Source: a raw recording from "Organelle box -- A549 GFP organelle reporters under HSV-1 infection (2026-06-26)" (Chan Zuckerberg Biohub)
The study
Live A549 human lung adenocarcinoma cells, each well carrying one GFP-tagged organelle marker, were left uninfected or infected with mCherry-tagged herpes simplex virus 1 at MOI 3 and imaged every 3 h on a spinning-disk confocal.

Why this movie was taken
It is one of 9 uninfected control fields (well A6) for the CLTA marker, for comparison with 32 infected fields (wells B6, C6). The collection records organelles with and without infection; this field was not chosen for any event. Top left: GFP-CLTA, marking clathrin-coated vesicles, a maximum projection that may not span the cells' whole depth. Top right: label-free phase, one plane. Bottom left: the channel for the virus's mCherry, one plane; no virus was added here. Bottom right: Hoechst (DNA), one plane. Seven frames, at 0 to 18 h after virus was added to the infected wells; 0.352 µm per pixel. Fluorescence has fixed contrast and gamma 0.7, and the brightest parts can saturate. Bleaching, drift and focus are uncorrected. Cells can move, divide or detach unseen between frames; fields of one well may overlap.

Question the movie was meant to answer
Without virus, do the distribution and brightness of GFP-CLTA, the cells and their nuclei change over 18 h, and if so how?

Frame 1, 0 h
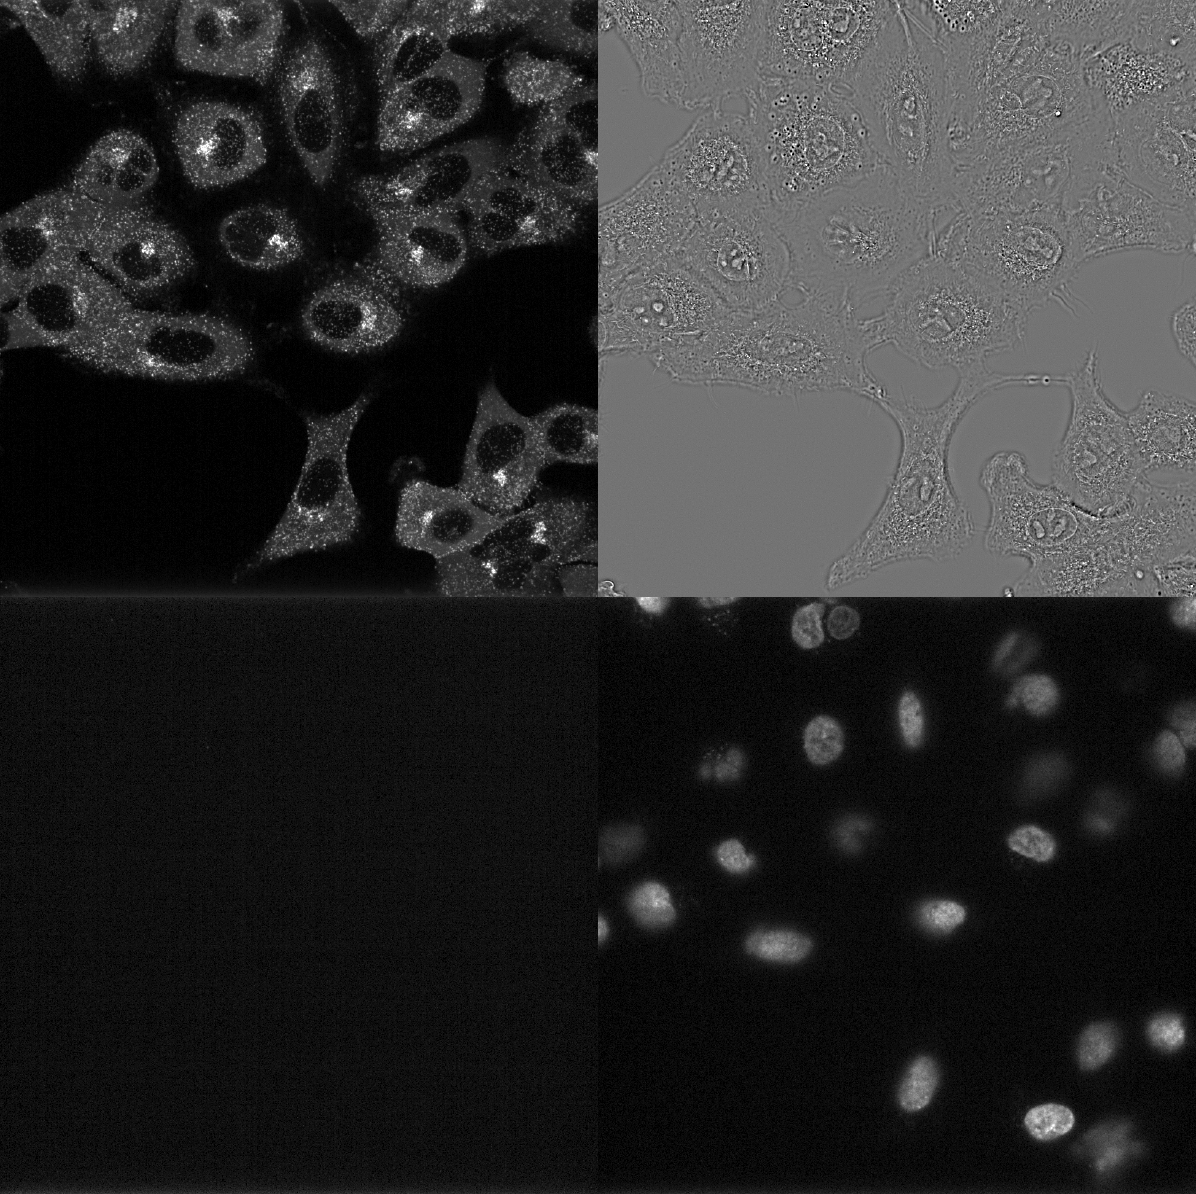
These A549 lung carcinoma cells carry GFP on clathrin light chain A, a subunit of the three-legged triskelia that assemble into coats on budding membrane. From other work, AP2 recruits clathrin to the plasma membrane for endocytosis, while AP1 and GGA adaptors recruit it to the trans-Golgi network and endosomes. Coats form and disassemble within seconds to minutes, so three-hourly frames report the steady-state distribution, not single budding events. This well sets the uninfected baseline for judging what HSV-1 does to that distribution.

The cells look like a mostly healthy, interphase, subconfluent culture, with GFP-positive cell bodies over about half the field. Nearly every cell shows scattered GFP-CLTA puncta, probably coated pits and vesicles, plus one bright cluster beside the nucleus, probably trans-Golgi and recycling endosome clathrin. The haze between them fits unassembled triskelia in the cytosol, which the nucleus excludes; puncta over nuclei probably lie above or below them in the projection. Phase shows well-spread cells with thin margins extending past the obvious GFP, and an elongated cell reaching toward its neighbours across open substrate. Most nuclei are smooth ovals, but a few are lobed or fragmented, a variation already present when imaging starts. One compact cell is an exception: it is densely granular in phase, with no clear nuclear shadow and almost no Hoechst, so it may already be stressed or lie out of the DNA plane. Blurred nuclei are probably out of plane. The mCherry channel is dark, as expected without virus.

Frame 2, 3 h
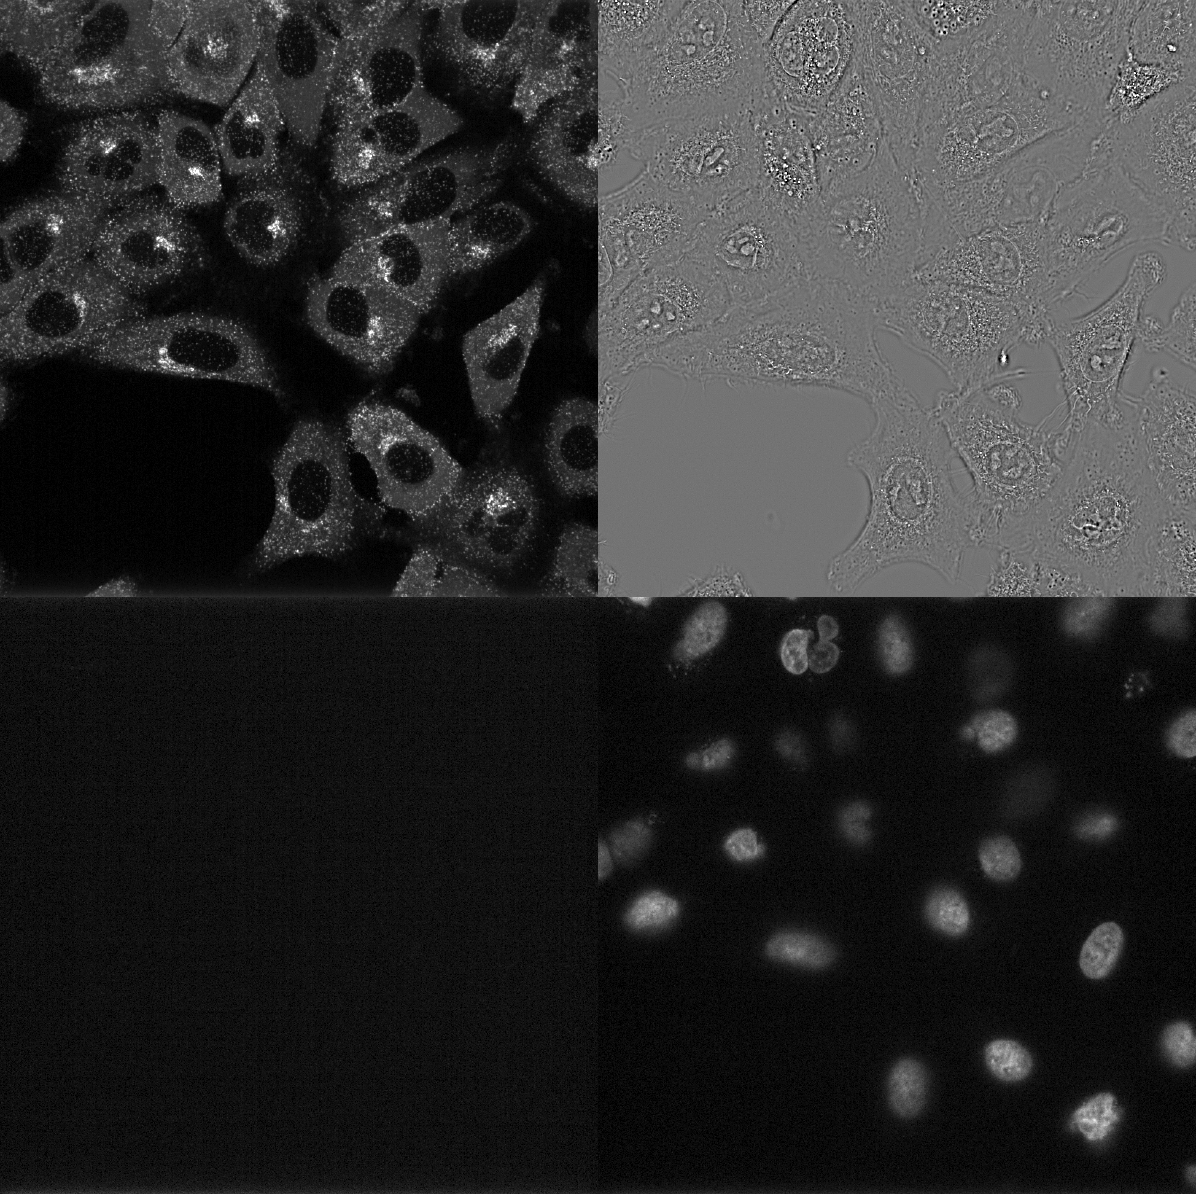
The cells are migrating, respreading and probably already dividing while their clathrin organisation holds steady. The elongated cell has broadened, and its long arms toward its neighbours have shortened or been absorbed into a wider body. Cells from the lower group have apparently advanced into the gap above them, one now spindle-shaped, though three-hour gaps leave some identities uncertain. Actin-driven protrusion and adhesion turnover probably power this. In the upper group, a squarish granular cell with one nucleus has given way to two narrower adjoining cells with matching dim nuclei, each with its own GFP-CLTA cluster. They are probably daughters of a division missed between frames, although a neighbour moving in beside the original cell could look similar.

GFP-CLTA still marks scattered puncta and a juxtanuclear cluster in most cells, at similar brightness. In the cell bordering the large open area, the cluster now curves along the gap-facing side of the nucleus; in the broadened cell it looks more dispersed. Either could be Golgi–endosome repositioning as the cell changes shape, or a change in focal depth.

No cell is caught in mitosis. Multilobed nuclei persist, and the compact granular cell now shows speckled Hoechst: possibly nuclear fragmentation, micronuclei or DNA out of plane, so death is unproven. Without virus, motility, reshaping and probably division are therefore part of the baseline.

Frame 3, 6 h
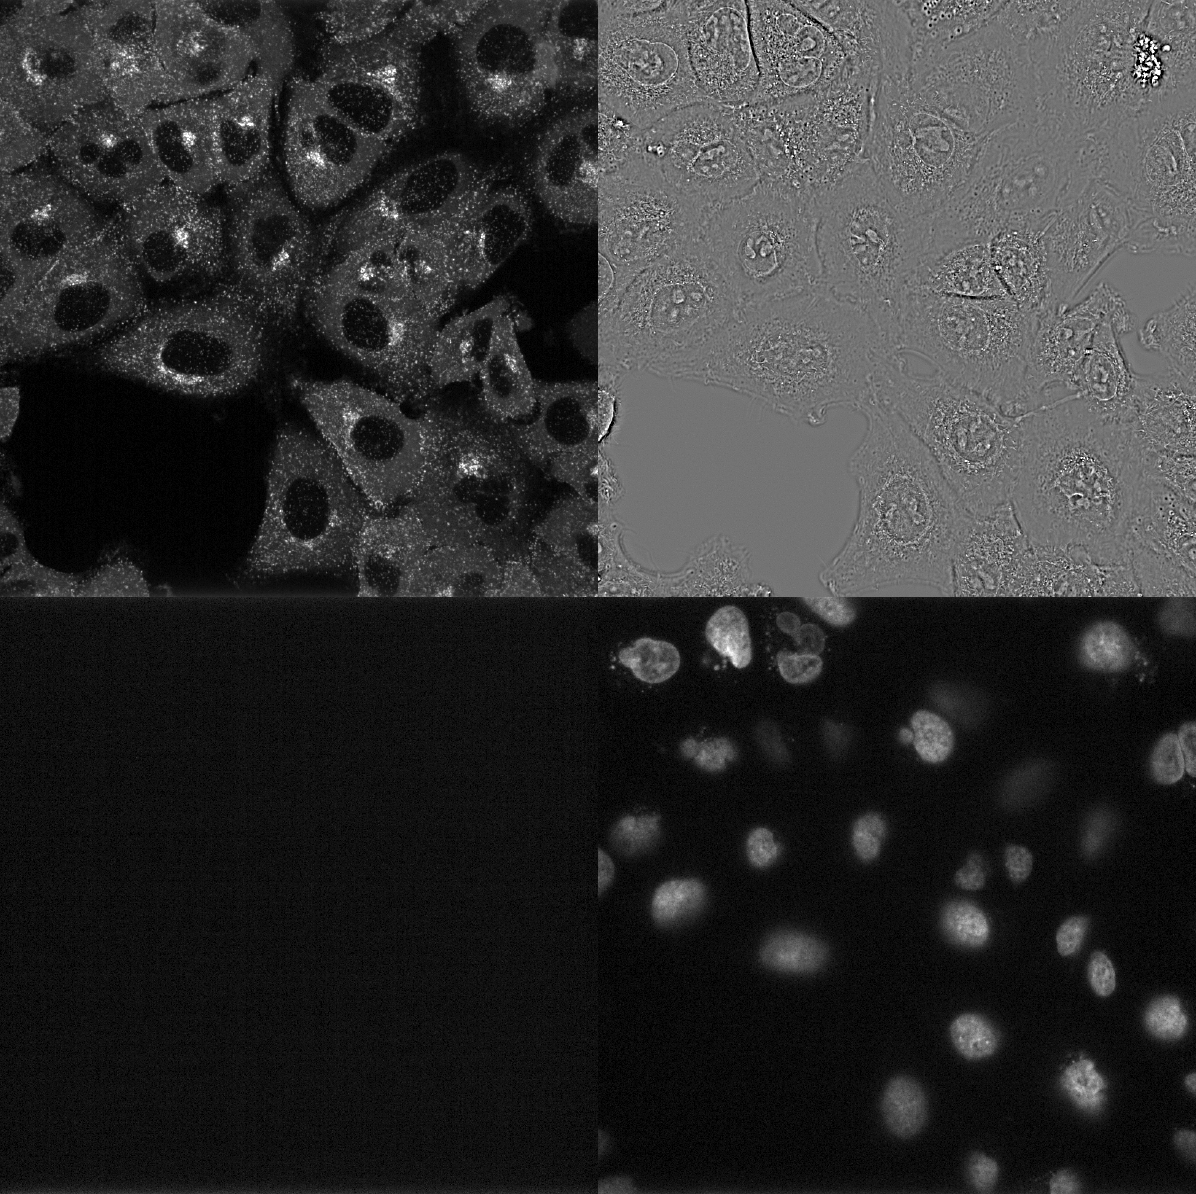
At least two cells have apparently divided, so this control culture is proliferating. The spindle-shaped cell, which had one oval nucleus at 3 h, is replaced by two small adjoining cells with smaller nuclei. In the crowded group beside it, one nucleus gives way to a similar small pair with a sharp new cell border in phase. Mitosis itself fell between frames. In other cells the Golgi disperses at mitosis and reassembles afterward; here each presumed daughter already has a juxtanuclear GFP-CLTA cluster, so that clathrin pool has probably been rebuilt or inherited. Elsewhere, puncta and clusters look much as before.

The compact granular cell has become a refractile clump with little GFP-CLTA left, making death likelier, though the cause is unknown. Its Hoechst specks could be DNA fragments; similar specks beside several intact nuclei could be micronuclei or dye in other compartments.

Cells are also advancing into the large gap from its lower and outer edges. mCherry stays dark.

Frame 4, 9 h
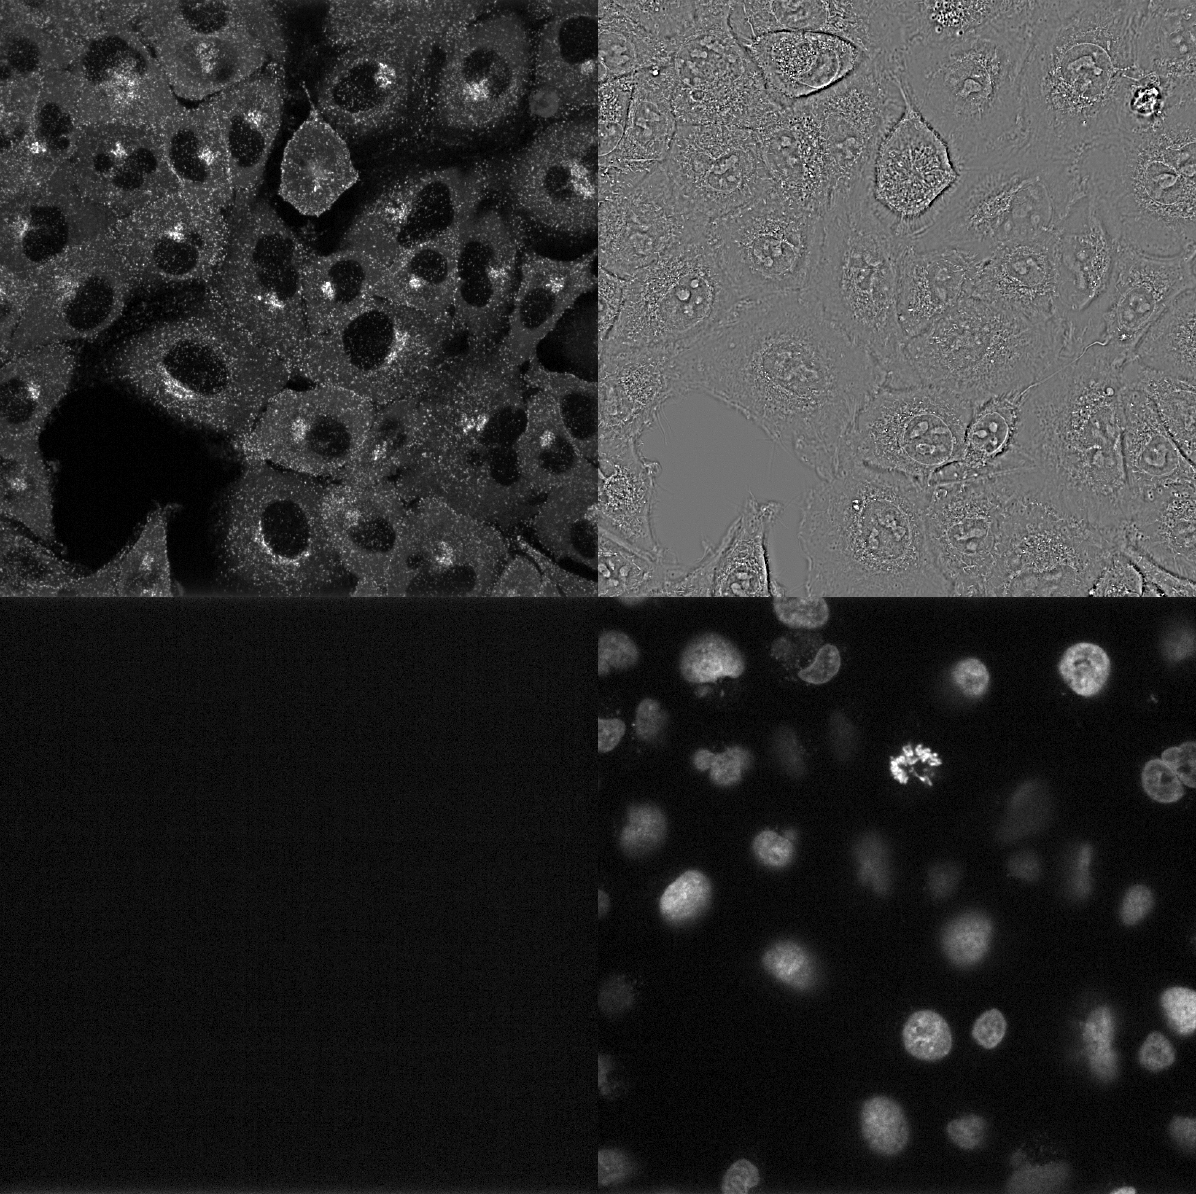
A cell caught in mitosis now confirms that this control culture is dividing. The cell, probably the one whose nucleus had a small side lobe at 6 h, has drawn in its margins, leaving a thin retraction fibre. Its chromosomes are bright, separate and arranged in an open ring, which fits prometaphase viewed roughly along the spindle axis. GFP-CLTA is no longer excluded from a nuclear area, as expected after envelope breakdown, and the usual compact juxtanuclear cluster is replaced by diffuse signal with a modest central enrichment. In other cells clathrin binds spindle microtubules with TACC3 and ch-TOG; the enrichment could be that, or remnants of dispersed Golgi clathrin.

The presumed daughters in the crowded group have separated and spread, each keeping its GFP-CLTA cluster. Cells have also narrowed the large gap from several sides and nearly closed the smaller one. The refractile clump has compacted further, consistent with a corpse. Interphase clathrin is otherwise steady, and mCherry stays dark.

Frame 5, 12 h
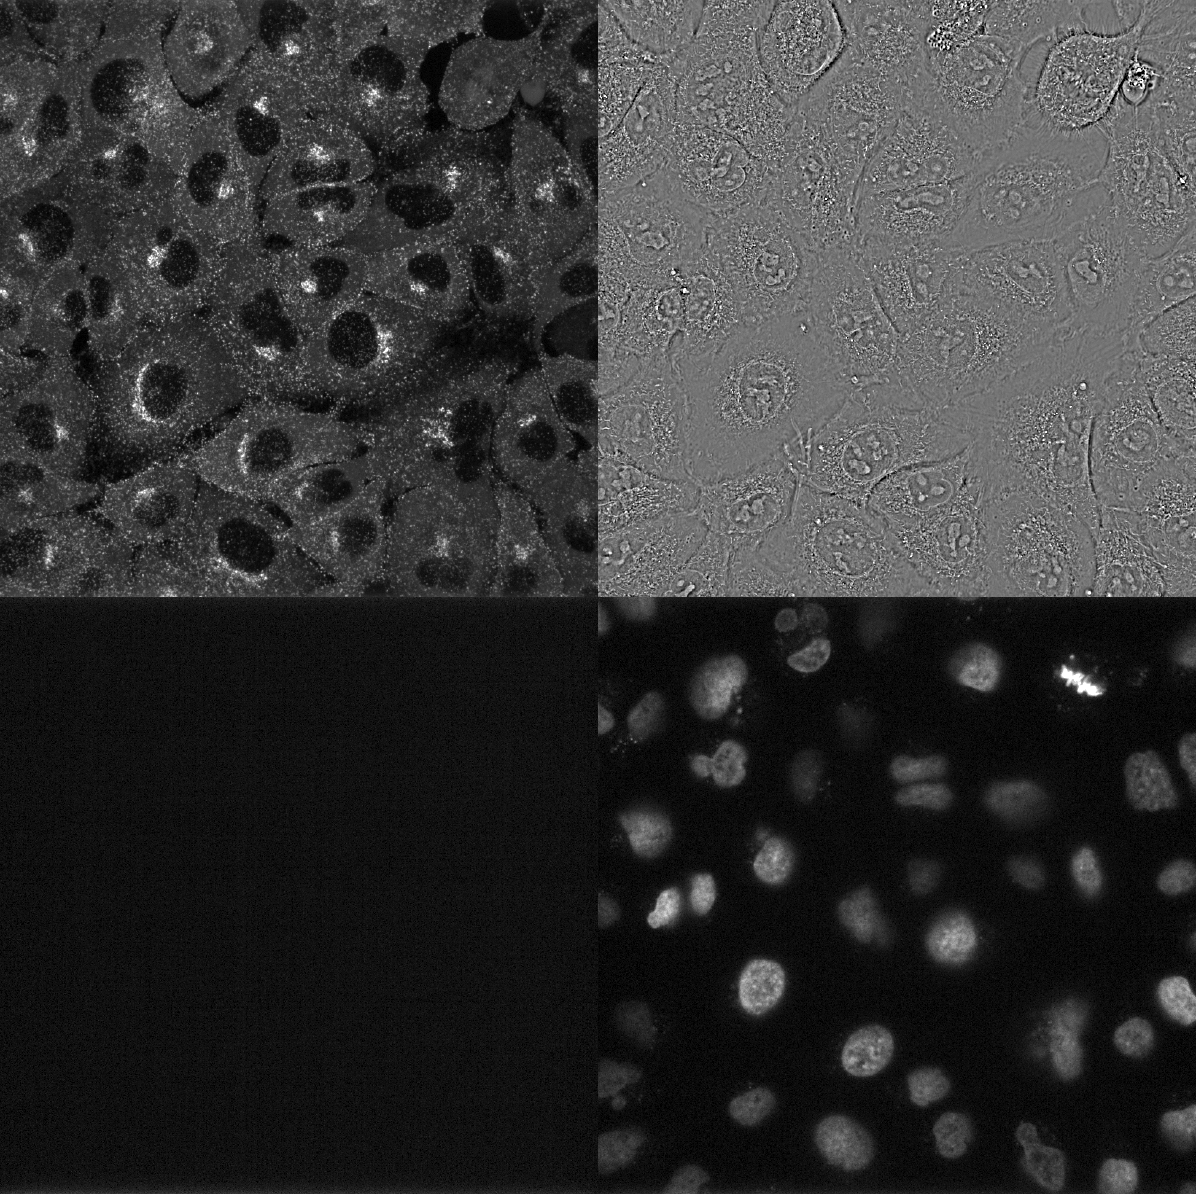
The prometaphase cell has completed division: two daughters now lie back to back, with flattened, parallel nuclei and a new membrane border between them. The daughters lie side by side in the culture plane, so the spindle probably rotated after the ring stage, or that ring was not truly viewed end-on. Each daughter has a compact GFP-CLTA cluster on the nuclear side away from the division plane, so juxtanuclear clathrin is rebuilt within 3 h, probably as Golgi membranes regather around the former pole's centrosome.

A second small pair, replacing one bright nucleus in the group above the large gap, has similar outward-facing clusters. Near the refractile clump, another cell has rounded up with a bright metaphase plate seen edge-on; its GFP-CLTA is diffuse and lacks a compact cluster. Hoechst specks off the plate could be unaligned chromosomes.

Spreading cells have nearly closed the large gap. Interphase clathrin is otherwise steady, and mCherry stays dark.

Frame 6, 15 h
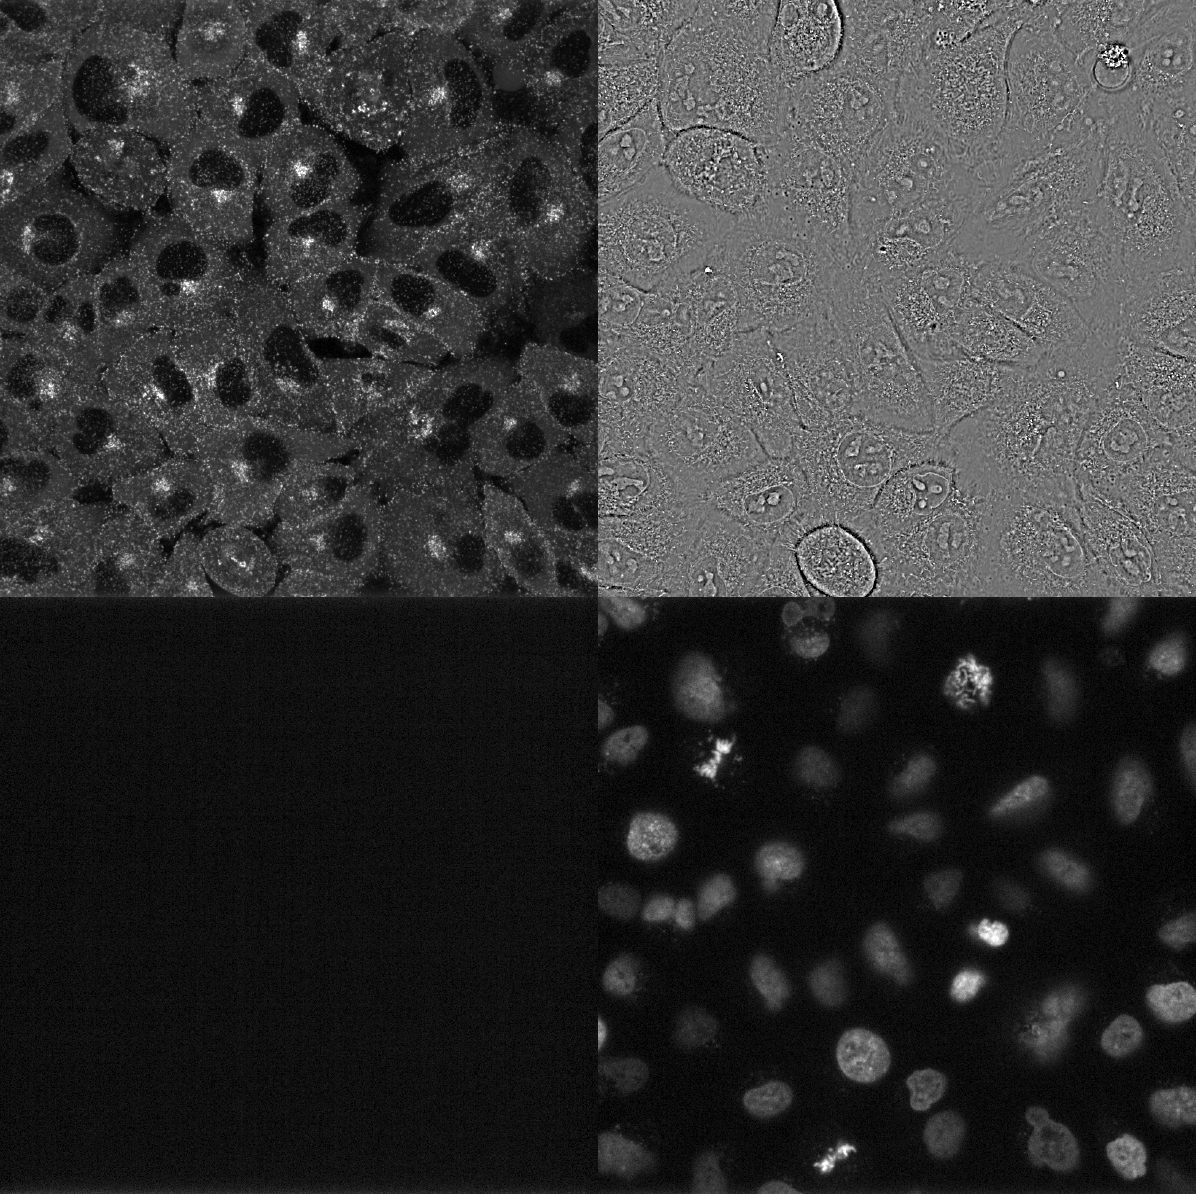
More cells are in mitosis than in any earlier frame, with three caught at different stages. In one, the chromosomes have condensed into separate threads that still fill a nucleus-sized area, fitting late prophase or early prometaphase. Its compact juxtanuclear GFP-CLTA cluster has broken into coarse spots around and over the chromatin, while the cell is still fairly spread. This fits early fragmentation of Golgi and endosomal membranes; in other cells the Golgi ribbon is unlinked in G2 before mitotic entry (PMC9263219).

A second mitotic cell, not the earlier prometaphase one, had a multilobed nucleus from the first frame. It now has an irregular plate with stray chromosome pieces, suggesting incomplete alignment, and still carries a compact patch of bright GFP-CLTA spots at one end of the plate. A rounded cell near the lower edge has a metaphase plate with a few coarse GFP-CLTA spots against it. The clathrin cluster is therefore not fully dispersed in every mitotic cell; these remnants could be Golgi–endosomal pieces, while spindle-bound clathrin should look more diffuse.

Two small, bright nuclei replace one large nucleus near the centre; still compact, they are probably late telophase or early G1, with clathrin clusters only partly regathered. The large cell with the curved cluster has probably also divided. The earlier metaphase cell is no longer rounded, though its daughters are uncertain.

The layer is nearly confluent; interphase clathrin is steady and mCherry dark.

